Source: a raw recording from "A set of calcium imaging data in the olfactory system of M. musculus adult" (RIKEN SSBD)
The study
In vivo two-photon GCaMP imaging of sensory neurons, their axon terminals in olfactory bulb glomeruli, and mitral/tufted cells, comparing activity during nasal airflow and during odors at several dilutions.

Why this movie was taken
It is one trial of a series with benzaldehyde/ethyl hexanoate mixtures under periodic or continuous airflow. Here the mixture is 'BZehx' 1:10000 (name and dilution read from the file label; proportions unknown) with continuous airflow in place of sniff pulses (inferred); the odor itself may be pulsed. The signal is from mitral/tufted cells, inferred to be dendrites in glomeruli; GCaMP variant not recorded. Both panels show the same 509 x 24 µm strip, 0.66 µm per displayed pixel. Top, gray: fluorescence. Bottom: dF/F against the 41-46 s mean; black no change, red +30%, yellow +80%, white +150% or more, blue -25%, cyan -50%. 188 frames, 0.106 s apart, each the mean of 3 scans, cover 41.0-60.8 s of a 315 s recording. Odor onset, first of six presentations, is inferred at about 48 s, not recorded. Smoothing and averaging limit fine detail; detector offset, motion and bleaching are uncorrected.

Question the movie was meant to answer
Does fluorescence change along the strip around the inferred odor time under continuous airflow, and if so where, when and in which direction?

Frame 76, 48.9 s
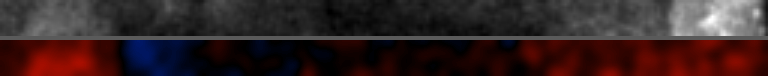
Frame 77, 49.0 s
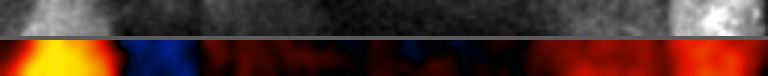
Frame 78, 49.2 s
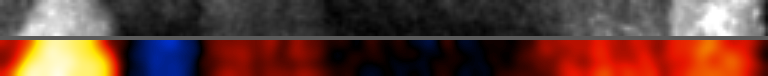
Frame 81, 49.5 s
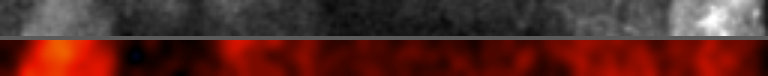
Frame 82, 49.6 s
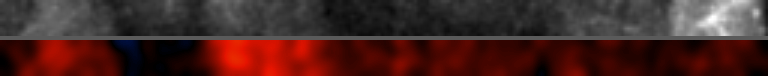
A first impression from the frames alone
Two matched bursts about 0.6 s apart under presumed continuous airflow, with no third. Seen: calcium at the far-end core peaks near 120% at about 49.2-49.3 s, falls to about 15% at 49.6 s, returns to about 110% at 49.8 s, then no third burst follows. The tuft, several hundred micrometres away, joins both within a frame at 30-40%. Continuous airflow should remove sniff pacing, so the trough needs another cause. My notes report nearly the same peak times in another continuous-airflow trial and in a periodic one, which makes free-running breathing unlikely. Inference: either the odor reached the nose in two pulses, or inhibition recruited by the first burst cut it off and then released it. The second would be an odor-triggered rhythm generated in the bulb.

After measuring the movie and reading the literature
Two odor bursts probably follow two odor pulses
In all three mouse recordings checked, two patches of olfactory bulb output-cell signal lit up twice about 0.6 seconds apart, even in the two with steady airflow, most likely because the odor itself came in two pulses, although the odor supply was not recorded.

The cause of the double burst cannot be tested here: no odor, airflow or breathing trace exists, and there is one presentation in each of three movies. What is seen is secure. In the far glomerulus dF/F rises to about 118% at 49.15 s, falls to 16% at 49.58 s and returns to 112% at 49.79 s; the tuft goes 40, 8 and 32%. Every column strip of both shows exactly two peaks (11/11 and 14/14). Duplicated frames, motion and saturation do not explain it, and a neighbour dims while the far core brightens. Averaging three fast scans could shift a peak by part of a frame, not create two.

The far core and tuft repeat the pair in 3 of 3 movies, two continuous and one periodic. Other regions vary. At 3 SD the pair appears in 3 of 6 regions in this movie and 5 of 6 in the other continuous one; a region at x 570-660 has one clear event in every movie. The claim is therefore confined to far core and tuft.

In the periodic trial every region beats at 1.67 Hz, one artificial sniff per 0.60 s. The continuous trials have no excess at that frequency in any of six regions, before or after odor, so ongoing breathing or residual sniffing is a poor explanation. Yet the odor response has two bursts 0.62-0.66 s apart. I infer that odor arrived in two pulses, an option the record allows, at about 85%. Two shifted copies of one waveform fit far and tuft well (R2 0.93-0.98).

The rival is inhibition that cuts off the first burst and releases a rebound. It predicts a sharper end to the first burst; instead the first falls no faster than the second, near-ties aside. The tuft undershoots only after the second. Several measurements lean the other way: the interval is slightly longer than the sniff period, up to 0.73 s by half-rise, one region responds once, the middle region in this movie has peaks 0.32 s apart, and the dim region fits two copies poorly (R2 0.57-0.72). I leave the rival about 8%, and its strict form 6%. Odor pulses and brief flow transients cannot be separated.

The nearest paper opened is PMC9145232: mitral and tufted cells couple to 2 Hz odor pulses. In rats, continuous clean airflow induced no slow rhythm (PMC3027679). The likely source, Iwata et al. 2017 (cited), could not be opened; the file label suggests Figure 7 or S7. Little is left as new. This is best read as stimulus following, and nostril concentration and flow traces would settle it.

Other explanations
A. Bulb-generated cycle: inhibition after burst 1, then one rebound, during one long odor pulse (about 8%). For: the far trough nearly reaches baseline, the tuft undershoots after burst 2, the interval is slightly longer than the sniff, and one region responds once. Against: burst 1 does not decay faster than burst 2 in far or tuft in 3 of 3 movies, apart from near-ties; the interval nearly equals the experimenter's sniff period; no damped third cycle. Inhibition ending both bursts alike is not excluded.
B. Breathing or residual sniffing (about 4%). Against: 1.67 Hz amplitude in continuous trials is within the other-frequency range in all six regions, before and after odor, in both movies, while all six exceed it in the periodic movie. Breaths triggered by the valve or exposed only by odor are not excluded.
C. Motion, focus, bleaching, display, averaging or spliced frames (below 1%): see checks.
D. Mislabelled periodic trial (about 2%). Against: the absence of sniff locking outside the bursts.

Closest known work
Nearest: PMC9145232 (passages opened). Mouse M/T cells couple to odor pulses at 2 and 20 Hz, more than to constant odor. Same: output cells follow pulsed odor at about this rate. Different: electrophysiology, free breathing, known pulses. Left as new: only the same behaviour in GCaMP signal under steady airflow, and that depends on the pulses being real.
PMC3027679 (passages opened): in rats, continuous deodorized airflow uncoupled from breathing never induced a slow LFP rhythm. Same: steady flow gives no slow rhythm. Different: rat, LFP/units, no odor in that test.
PMC7378796 (passages opened): GCaMP6f follows sniff locking with a 75-100 ms delay; cites Iwata 2017.
PMC8578712 (passages opened): inhalation-linked transients under artificial inhalation in double-tracheotomized mice; not continuous flow.
PMC7335155 (passages opened): mixture antagonism in OSNs; only a lead to Iwata 2017.
PMC13330860 (abstract opening only): theta oscillation and human bulb odor responses; relevant only to rival A.

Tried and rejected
Free-running breathing or residual sniff rhythm: no 1.67 Hz excess in either continuous movie, periodic movie as positive control. An earlier power-to-median ratio (1-12 against 115-850) agreed, but its median denominator is crude, so the regression in a check is preferred. Faster cut-off of burst 1: not seen. Motion, duplicated frames, saturation: rejected. Conduction delay from tuft to far core: best lag within 0.01 s of zero, below resolution. Exact timing match between continuous trials: rejected, 0.16-0.17 s offset. The claim that every region shows the pair: rejected, 3/6 and 5/6 regions at 3 SD.
Processing: each frame averages 3 scans at 28 Hz, far shorter than 0.6 s, and 4 um blur cannot create separate bursts in time. Averaging can blunt peaks and shift times by part of a frame; blur mixes neighbouring regions only near borders. Display offset inflates gray amplitudes. The excerpt shows only the first of six presentations, so repeatability within a recording is untested. The single optical plane cannot separate mitral from tufted dendrites.

